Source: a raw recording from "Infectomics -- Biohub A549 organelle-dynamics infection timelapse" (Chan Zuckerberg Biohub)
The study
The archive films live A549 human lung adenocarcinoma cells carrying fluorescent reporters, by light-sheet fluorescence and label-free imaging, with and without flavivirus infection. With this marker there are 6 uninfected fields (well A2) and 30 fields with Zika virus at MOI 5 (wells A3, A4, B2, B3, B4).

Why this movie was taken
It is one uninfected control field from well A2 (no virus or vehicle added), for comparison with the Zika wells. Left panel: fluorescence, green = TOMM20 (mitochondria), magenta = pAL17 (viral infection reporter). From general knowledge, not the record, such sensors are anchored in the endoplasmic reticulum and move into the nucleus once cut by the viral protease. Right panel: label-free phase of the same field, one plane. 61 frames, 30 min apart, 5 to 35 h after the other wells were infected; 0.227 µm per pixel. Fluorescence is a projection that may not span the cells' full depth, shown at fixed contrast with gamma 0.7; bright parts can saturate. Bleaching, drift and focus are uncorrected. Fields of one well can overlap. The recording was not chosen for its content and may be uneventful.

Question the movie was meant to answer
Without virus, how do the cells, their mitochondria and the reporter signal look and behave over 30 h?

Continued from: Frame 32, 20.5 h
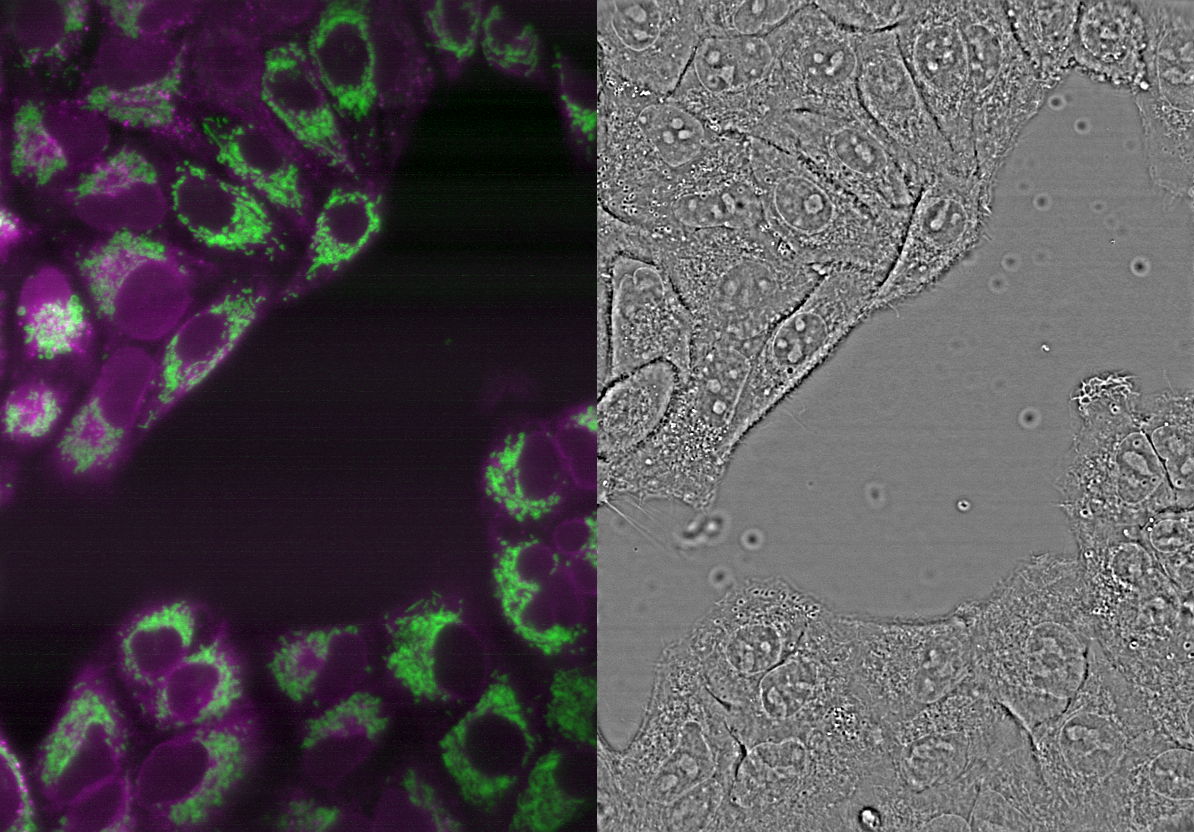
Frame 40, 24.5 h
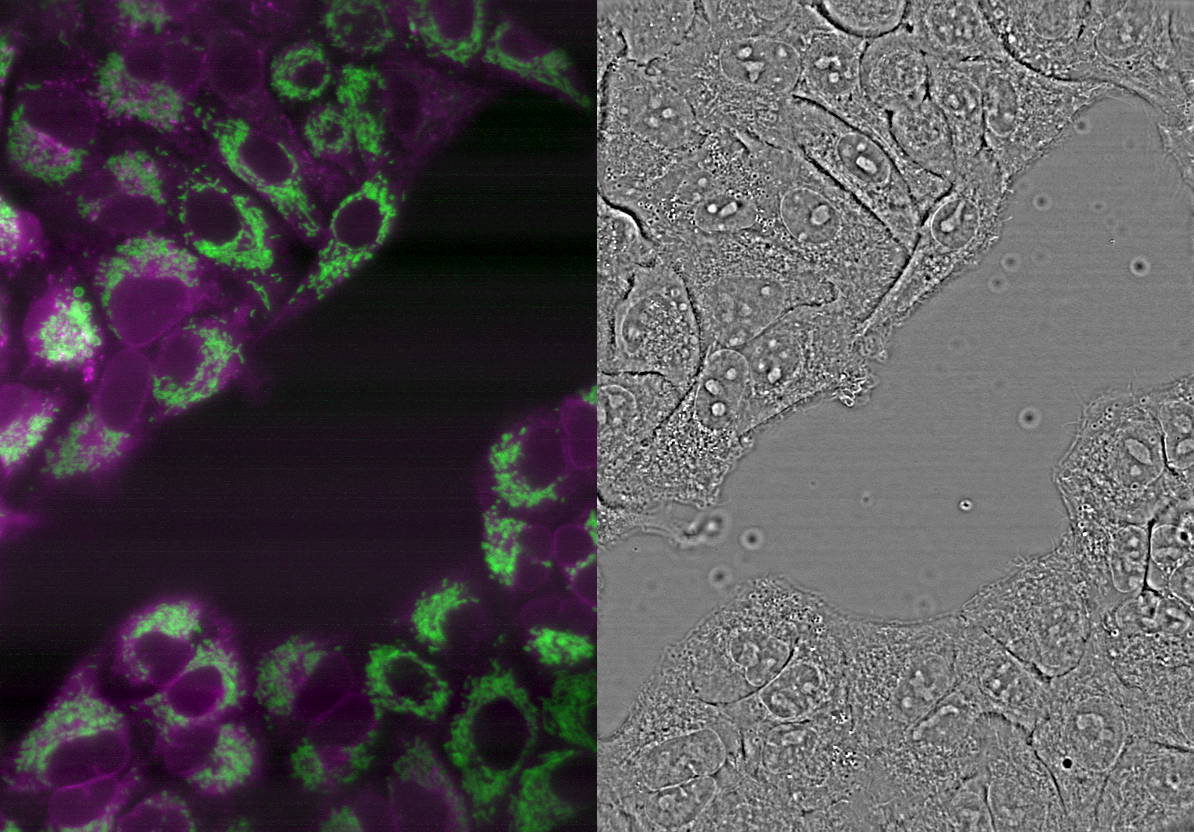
Proliferation continues without virus, with at least five more divisions. In the upper island, one cell near the tip rounds at 21.0 h and is a blebbing pair by 21.5 h; its neighbour rounds at 23.5 h and is a pair at 24.0 h, and by 24.5 h its small daughters are nestled together, TOMM20 ringing their nuclei. The crescent-network cell at the right-hand island's edge becomes two by 21.5 h. Beside the gap, another is a sphere at 22.5 h, two daughters at 23.0 h and flat by 24.0 h. A reporter-rich cell in the left lower island rounds at 23.0 h, its nuclear pool dispersed, and probably divides, as does a cell rounded at the lower border at 22.0 to 22.5 h.

The right-hand island's blebby edge smooths into a broad lamella by 21.0 h, favouring transient ruffling over my suggested retraction. From 24.0 h the edge daughter along the taut margin shortens and ruffles, its mitochondria forming a crescent, so tension has probably eased.

The reporter-bright cell left by the division at the upper island's left border still has not respread: it stays compact, with densely clumped mitochondria, some ring-shaped, 6 h after rounding. Stress, high expression or crowding could explain this; virus is not needed. Interphase nuclei show no clear new filling.

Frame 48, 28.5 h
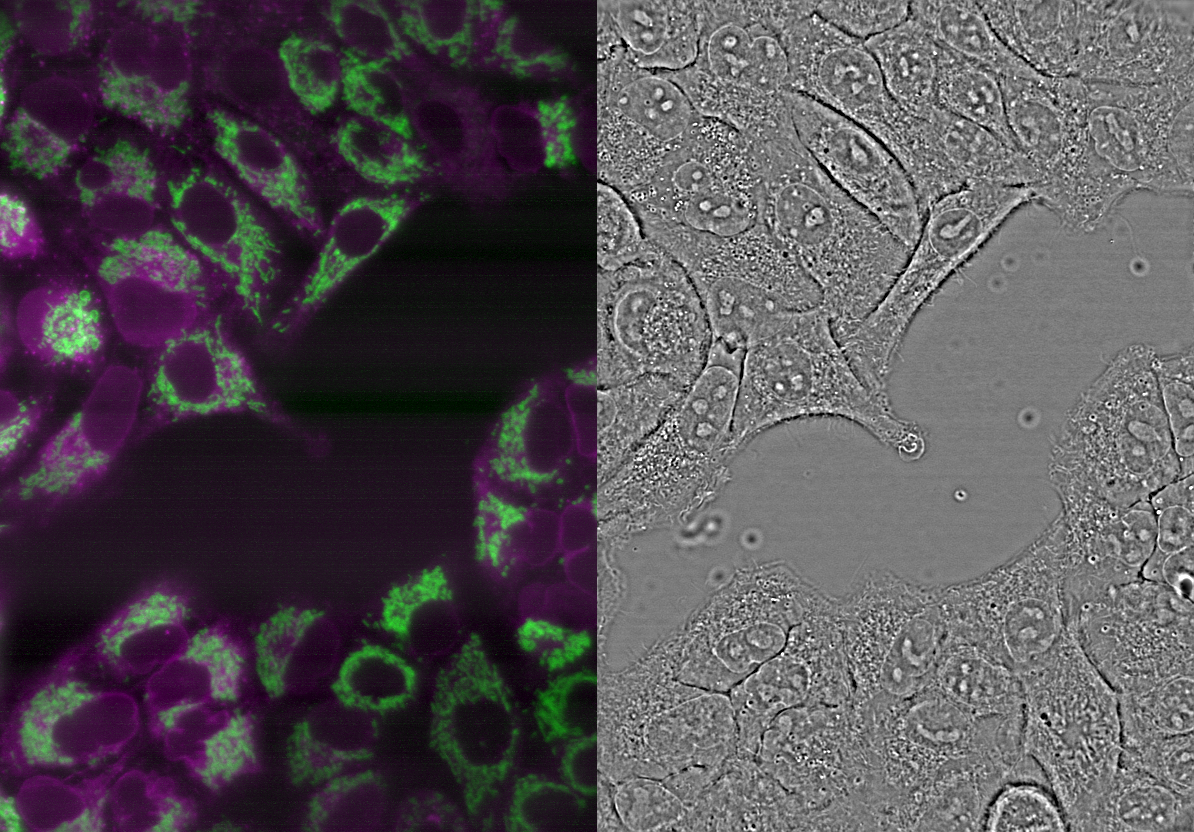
The islands mostly spend this interval spreading into the remaining bare substrate. At the right end of the upper island, cells advance until much of the former bay is covered. The edge cell that had ruffled sends out a process by 25.0 h, which tapers by 26.5 h and carries a small knob at 28.5 h. Its mitochondria change from crescent to ring, some entering the process base, while the tip has reporter but no obvious TOMM20. Smooth arcs now flank this process, so my suggestion that tension had eased holds only briefly; probably actomyosin pulls between its adhesions.

Division continues: in the right-hand lower island one cell is rounded at the field's edge at 26.0 h, and a neighbour is a sphere with scattered TOMM20 at 26.5 h and two small, mitochondria-ringed daughters at 27.0 h. Another has rounded at the lower border by 28.5 h. A compact mitochondrial ring in a lower-island cell persists throughout without rounding, so a ring alone predicts division poorly. The clumped-mitochondria cell survives, arguing against imminent death. Interphase cells show no clear new nuclear filling.

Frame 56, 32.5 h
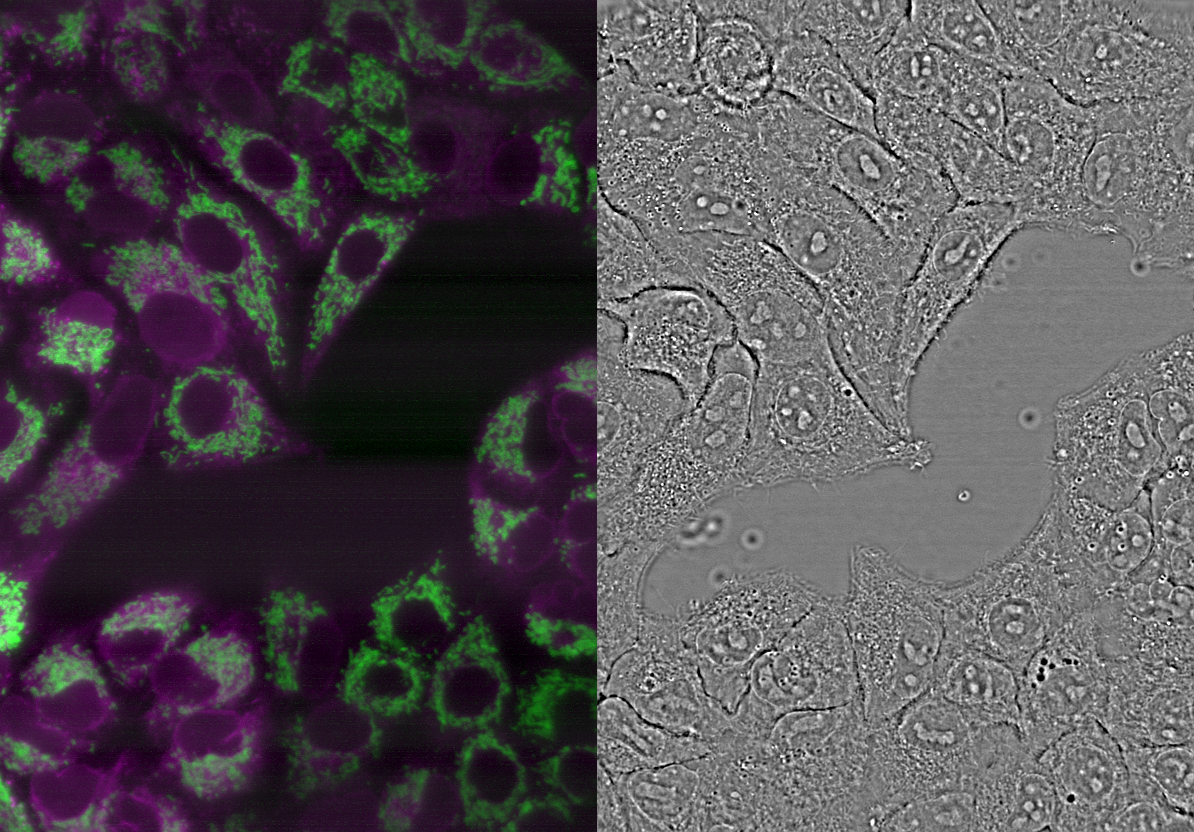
Division continues without virus as the two islands close the bare substrate between them. In the right-hand lower island, a large TOMM20-bright, reporter-poor cell goes from flat to two blebbing daughters within half an hour at 29.0 h. They have flattened by 29.5 h with mitochondria ringing both nuclei, which stay dark for reporter. A reporter-rich crescent-network cell in the left lower island is a sphere at 30.0 h and two cells at 30.5 h, and nuclear reporter returns. Reporter level therefore seems to be inherited from the mother, favouring uneven expression over a stage-driven switch. In the upper island one cell rounds at 30.5 h and is two by 31.0 h; another rounds at 32.0 h with condensed chromosomes.

The tapered edge cell shortens its process while a lamella fills the concave arc beside it, so protrusion is again outpacing tension. Its neighbours extend mitochondria toward the shared corner, and the islands join at the left border by about 30.5 h. The clumped-mitochondria cell survives; interphase nuclei show no clear new filling.

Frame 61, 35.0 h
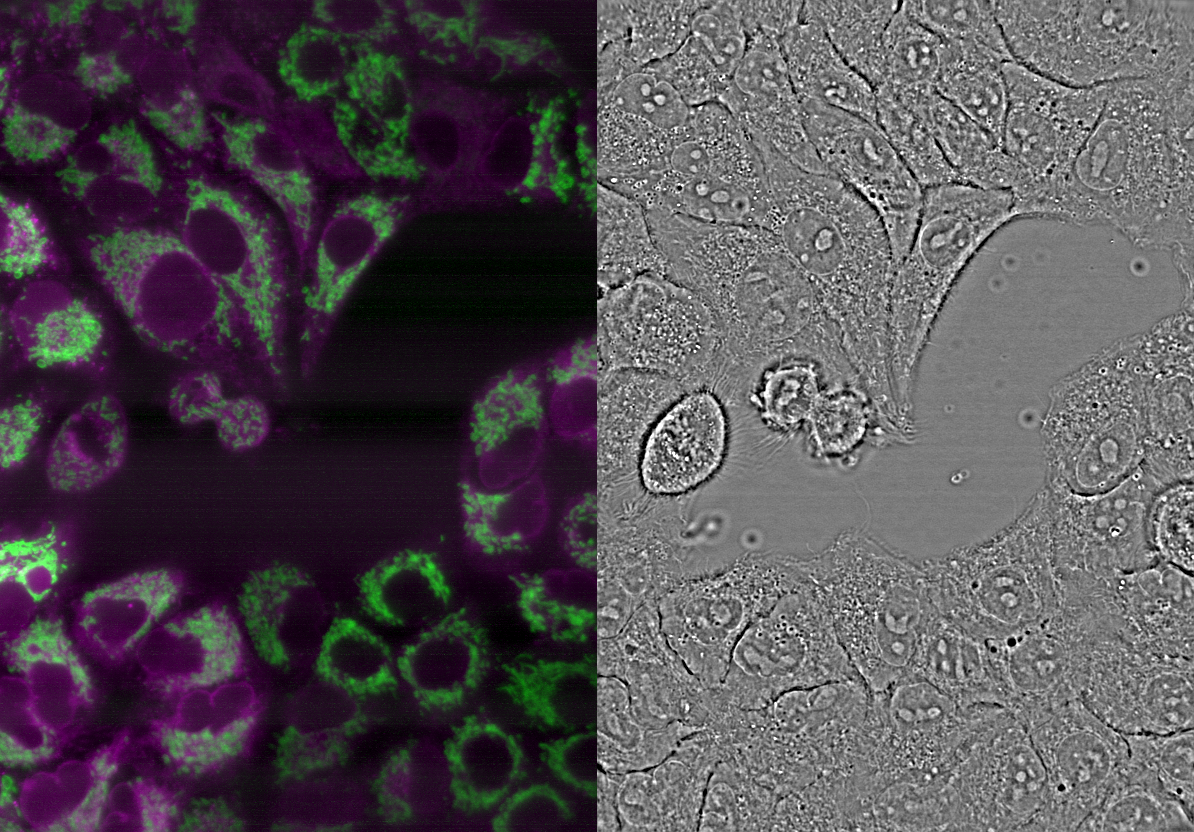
The tapered edge cell at the corner of the upper island divides, completing a cycle inside the movie: it was born at about 6.0 h, so it took about 29 h. Its mitochondrial ring, present since about 26.5 h, lasts until it is still flat at 34.0 h. It is rounded by 34.5 h with scattered TOMM20 fragments, and by 35.0 h has pinched into two blebbing halves. Its left neighbour, the lower daughter of the first tapered cell, spreads mitochondria from one side to both flanks of a smooth, reporter-filled nucleus by 34.0 h, then rounds at 35.0 h, trailing retraction fibres, its nuclear pool mottled, about 26 h after its own birth. That neighbour's sister is still undivided, so even sisters differ in timing. Another cell rounds in the right-hand island. Redistribution around the nucleus often precedes mitosis here, but at very variable lead times.

The lower islands' margin advances into the gap and its pointed process flattens, while the taut upper arc persists. The clumped-mitochondria cell survives.

Over 30 h, then, uninfected cells keep proliferating, spreading and remodelling mitochondria. Nuclear reporter varies between cells, disperses and returns with mitosis, and slowly dims even in a nucleus that never divides, with no clear new filling in interphase nuclei, so scoring infection needs each cell's own starting level and division history.

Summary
Uninfected A549 islands grow by two linked processes: cells divide, and margin cells spread over bare substrate. Together they take cell cover from about half of the field to about 85%. Divisions recur from 5.5 h to 35.0 h, and two cells followed from birth next enter mitosis about 26 and 29 h later. Each dividing cell rounds up, its TOMM20-labelled network scatters as short pieces, and within about an hour two daughters form, most of them respreading with mitochondria around their nuclei. In other cells, CDK1 and Drp1 drive this fragmentation, sharing mitochondria between daughters [PMC8595210]. Between divisions, networks shift among rings, crescents and elongated arrays, probably by microtubule transport with fusion and fission.

Margin cells alternate between taut, concave edges and lamellae, as if protrusion competes with actomyosin tension. The lower islands join by about 7 h, the upper and lower islands meet at the left border by about 30.5 h, and a smaller gap remains at 35.0 h.

Reporter fills many nuclei from the start. In reporter-rich cells it disperses at mitosis, probably through nuclear envelope breakdown, and returns afterward. Its puncta thin out, mostly between 11 and 20 h, and its overall signal falls to about 40% by the end, more than TOMM20 (about 60%).

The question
The movie answers it partly. It is clear on cell behaviour: without virus, cells survive, spread and divide repeatedly (5.5–6.0, 7.0–7.5, 8.5–9.5, 16.5–18.0 and 34.5–35.0 h), and mitochondria remain dynamic, fragmenting visibly at mitosis and reforming networks afterward. No labelled cell visibly dies.

The reporter baseline is less certain. Nuclear signal is present at 5.0 h without added virus, varies between cells, and showed no clear new filling in interphase nuclei. Its dimming is not only dilution by division, because a nucleus that stayed in interphase from 10.0 to 35.0 h lost about half its signal. Two other uninfected fields and two Zika fields of the experiment dim and lose puncta on a similar schedule, so bleaching or falling expression shared by all wells is likelier than a viral effect. Those Zika fields also start with reporter in nuclei. They later differ by strikingly filled nuclei and by clusters of blebbing, apparently dying cells, which this field lacks. That comparison was by eye, so cell-by-cell counts are still needed.

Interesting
1. Nuclear reporter cycles with mitosis (an upper-island cell, 7.0–8.0 h; tapered cell, 8.5–10.0 h; another, 13.5–15.0 h). A soluble pool may escape and be re-imported, which could mimic viral activation after division. I am confident of the cycle, less so of the cause. An NLS-mutant or cleavage-resistant reporter, imaged with a nuclear envelope marker every few minutes, would test it.

2. Mitochondria sometimes encircle the nucleus before mitosis, but lead times vary (about 1.5 h in one cell, about 8 h in another), one cell divided straight from a crescent, and some rings persisted without division. This may be G2 preparation or simply cell shape; confidence is low. A FUCCI cell-cycle reporter, with microtubule or kinesin perturbation, could separate them.

3. Reporter level seems to follow lineage: a reporter-poor mother gave reporter-dark daughters (29.0–29.5 h), while reporter-rich mothers gave filled nuclei. Stable expression differences are moderately likely. Separately, puncta disappear over hours in infected and uninfected fields alike, which points to culture or imaging history, such as recovery from handling; lysosomal turnover is a guess. Lineage tracking, bleaching controls and LAMP1 labelling would help.

